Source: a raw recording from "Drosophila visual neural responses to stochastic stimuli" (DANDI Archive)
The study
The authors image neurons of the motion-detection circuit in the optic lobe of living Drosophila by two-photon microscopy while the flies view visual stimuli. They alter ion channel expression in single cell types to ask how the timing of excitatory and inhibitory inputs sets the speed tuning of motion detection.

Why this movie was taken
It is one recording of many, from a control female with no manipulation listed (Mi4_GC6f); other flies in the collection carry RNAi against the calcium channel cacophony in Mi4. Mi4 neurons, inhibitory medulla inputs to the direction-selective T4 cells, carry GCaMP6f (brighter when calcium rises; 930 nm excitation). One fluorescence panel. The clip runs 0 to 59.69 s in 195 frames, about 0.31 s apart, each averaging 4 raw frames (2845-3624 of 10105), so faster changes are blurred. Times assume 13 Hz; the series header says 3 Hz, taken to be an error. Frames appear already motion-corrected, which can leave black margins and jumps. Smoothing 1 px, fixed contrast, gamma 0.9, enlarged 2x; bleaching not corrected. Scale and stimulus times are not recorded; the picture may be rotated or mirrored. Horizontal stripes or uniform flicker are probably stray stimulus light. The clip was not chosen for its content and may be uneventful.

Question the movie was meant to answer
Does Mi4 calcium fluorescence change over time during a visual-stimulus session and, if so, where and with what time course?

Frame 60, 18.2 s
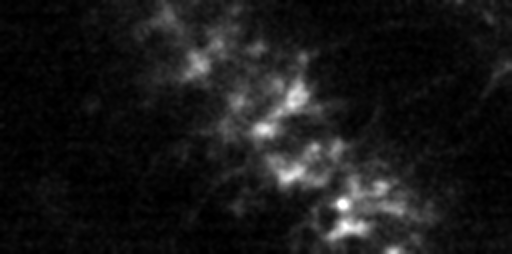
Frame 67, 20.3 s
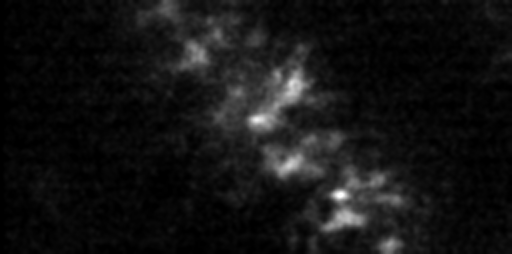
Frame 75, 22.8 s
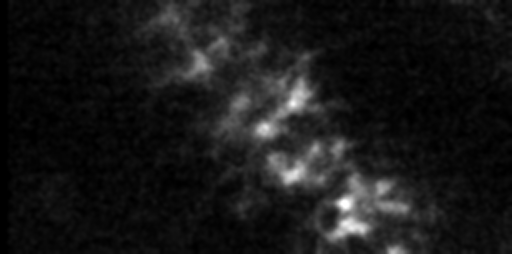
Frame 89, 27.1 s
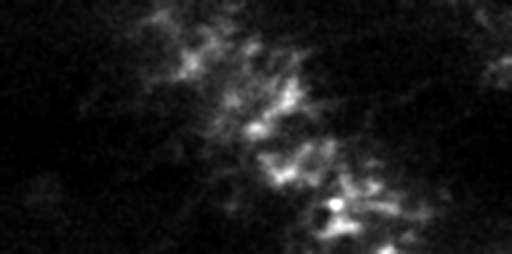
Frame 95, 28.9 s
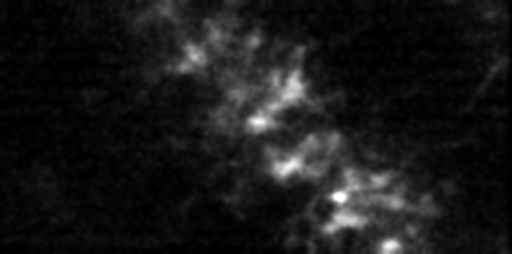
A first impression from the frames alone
An ON-type neuron brightens when stray stimulus light is absent and dims after it returns. The arbors tend to climb after the stripes fade (from about 2.8, 12.9, 22.9, 33, 43.4 and 52.9 s) and fall after they return. Other work describes Mi4 as an ON cell with sustained light responses, so more stimulus light should raise its calcium. Stripe light leaking into the detector would add signal, so leakage cannot produce dimming in the striped epochs. The opposite sign therefore needs an explanation: the stripe-free scene could be the effective one for these columns, a patterned scene could recruit an inhibitory surround, or the stripes could mark projector refresh and not luminance. The summary says another control had the opposite phase, so the stripes may not mark the same scene in every file.

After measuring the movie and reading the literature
Mi4 brightens when the screen starts flickering
In this one fly Mi4 cells glow about 18% brighter late in each roughly 5-second period when the background stripes vanish, but stray light does not vanish then, it fluctuates around the same average, so the evidence does not show a response of the wrong sign, and tissue movement may account for part or even most of the change.

First, what is missing: no stimulus log and no structural reference channel exist here, the focus test is mixed, and the epoch effect appears in only 2 of 5 usable movies.

Mi4 is an inhibitory input to T4 that responds to light increments. The first reader saw its arbors brighten when background stripes disappeared and asked why an ON cell should respond to less light.

The rhythm is real in this fly. Stripes alternate 5 s on, 5 s off, and the registered arbor signal is 17.8% higher late in the stripe-free half, in 6 of 6 cycles. It rises over 2-4 s, in 27 of 28 tiles.

The premise fails. After removing scattered fluorescence, stray light has the same mean with and without stripes (0.0058 and 0.0055), while its SD rises from 0.0013 to 0.0033. Across 5 of 5 usable movies, every stripe-free epoch fluctuates more than every stripe epoch (28 against 29 epochs, no overlap), with no detectable change in mean. Stripe spacing corresponds to 177-185 Hz in all five, assuming no flyback. Stripes therefore look like display refresh during a steady screen. That this is a grey interleave is inference.

Movement is the main rival. Tissue shifts and changes shape with the epochs. Shape explains more variance than the stimulus template, and a shape model trained only in stripe epochs predicts 11.4 of the 17.7% difference. Against this, the best-matched frames of neighbouring epochs still differ by 11-26% in 6 of 6 cycles, with a stripe-to-stripe null of 0.2%. Part of the size, and possibly most, could be focus.

The sign can be tested inside fluctuating epochs. Brighter stray light is followed 0.3 s later by brighter arbors in 2 of 3 controls (r=0.46, 0.49). This fly falls just short (0.25, limit 0.28). Neither of 2 RNAi flies shows it. The controls agree with published Mi4 voltage and the sustained calcium response in a review.

The epoch effect is not general: up in this fly and one RNAi fly, reversed in one control, weakly down in another RNAi fly, near zero in the third control.

Best explanation: a steady screen alternating with a fluctuating one (about 95%), and in this fly a slow ordinary response to the change, with some focus contribution (about 65%). Focus as main cause is about 25%, true inversion or surround suppression about 4%. The source paper could not be opened and may already show this. The mechanism is untested.

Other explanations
1) Stimulus-locked movement or focus change is the main cause. For: epoch-locked shift and shape, shape components outperform the template, and a stripe-trained shape model predicts 11.4 of 17.7%. Against: matched frames differ in 6 of 6 cycles with a 0.2% null; 27 of 28 tiles rise. About 25% as main cause, about 60% as a partial contributor.
2) True sign inversion, or suppression by a steady lit surround. For: only the epoch means, if stripes are read as more light. Against: mean stray light does not differ in 5 of 5 movies; ON-like lag in 2 of 3 controls. The negative lags in two cac-RNAi flies do not bear on this control. About 4%.
3) Stimulus light added to arbor pixels. Against: arbor swing about 0.055, mean leak change about 0.0005 or less. Under 1%.
4) Chance rhythm, or arousal evoked by the stimulus. Against chance: 6 of 6 cycles, p about 0.01. Arousal is untested. About 5%.

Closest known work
Nearest: PMC7069908 (opened at passages), a review citing Arenz et al. 2017: white-noise calcium imaging gives Mi4 a low-pass response without decay. Same: cell type, calcium, slow sustained response. Left as new: only the comparison of mean calcium between steady and fluctuating epochs, seen in one fly and inconsistent across five.
PMC8891015 (opened at passages): Mi4 membrane potential positively correlated with luminance under white noise. Same: ON sign, as in 2 of 3 controls here. Differs: voltage, patch recording.
PMC6823504 (opened at passages): Mi1 imaged at about 13 Hz under 60-120 Hz full-field stochastic stimuli, mild bleed-through subtracted. Same: imaging rate, stimulus type, stray light. Differs: Mi1, voltage and glutamate; no 5 s interleave found in the passages read.
PMC11450186 (abstract only): luminance gain control in transmedullary neurons; a lead only.

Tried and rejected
Simple row SD did not separate epochs; narrow-band power did. A first leak-to-arbor lag correlation was contaminated by scattered fluorescence: stripe epochs also showed it, up to 0.89 in rec_15983334. It was replaced by a scatter-corrected version and repeated in 9 settings: positive above the single-lag limit in 9 of 9 for rec_15982622 and rec_15983137, at or just above it for this fly, and negative in 9 of 9 for both cac-RNAi movies. Two RNAi flies with residual-scatter risk allow no genotype claim. The uncorrected SD difference was not significant in rec_15983334 (p=0.46), but was after correction (p=3e-8). The phase fit for rec_15983212 was meaningless (r=0.24).

Averaging and processing: each frame averages 4 raw frames, which blurs fast changes and limits the lag test to 0.31 s steps; it cannot make a 10 s cycle unless faster stimulus changes alias, which is unlikely for 6 regular arbor cycles. Clipping at the black level slightly biases background means. The single plane can turn z movement into brightness, the one serious concern. A 60 s excerpt gives only 6 cycles. Literature searches found no paper on this exact comparison.

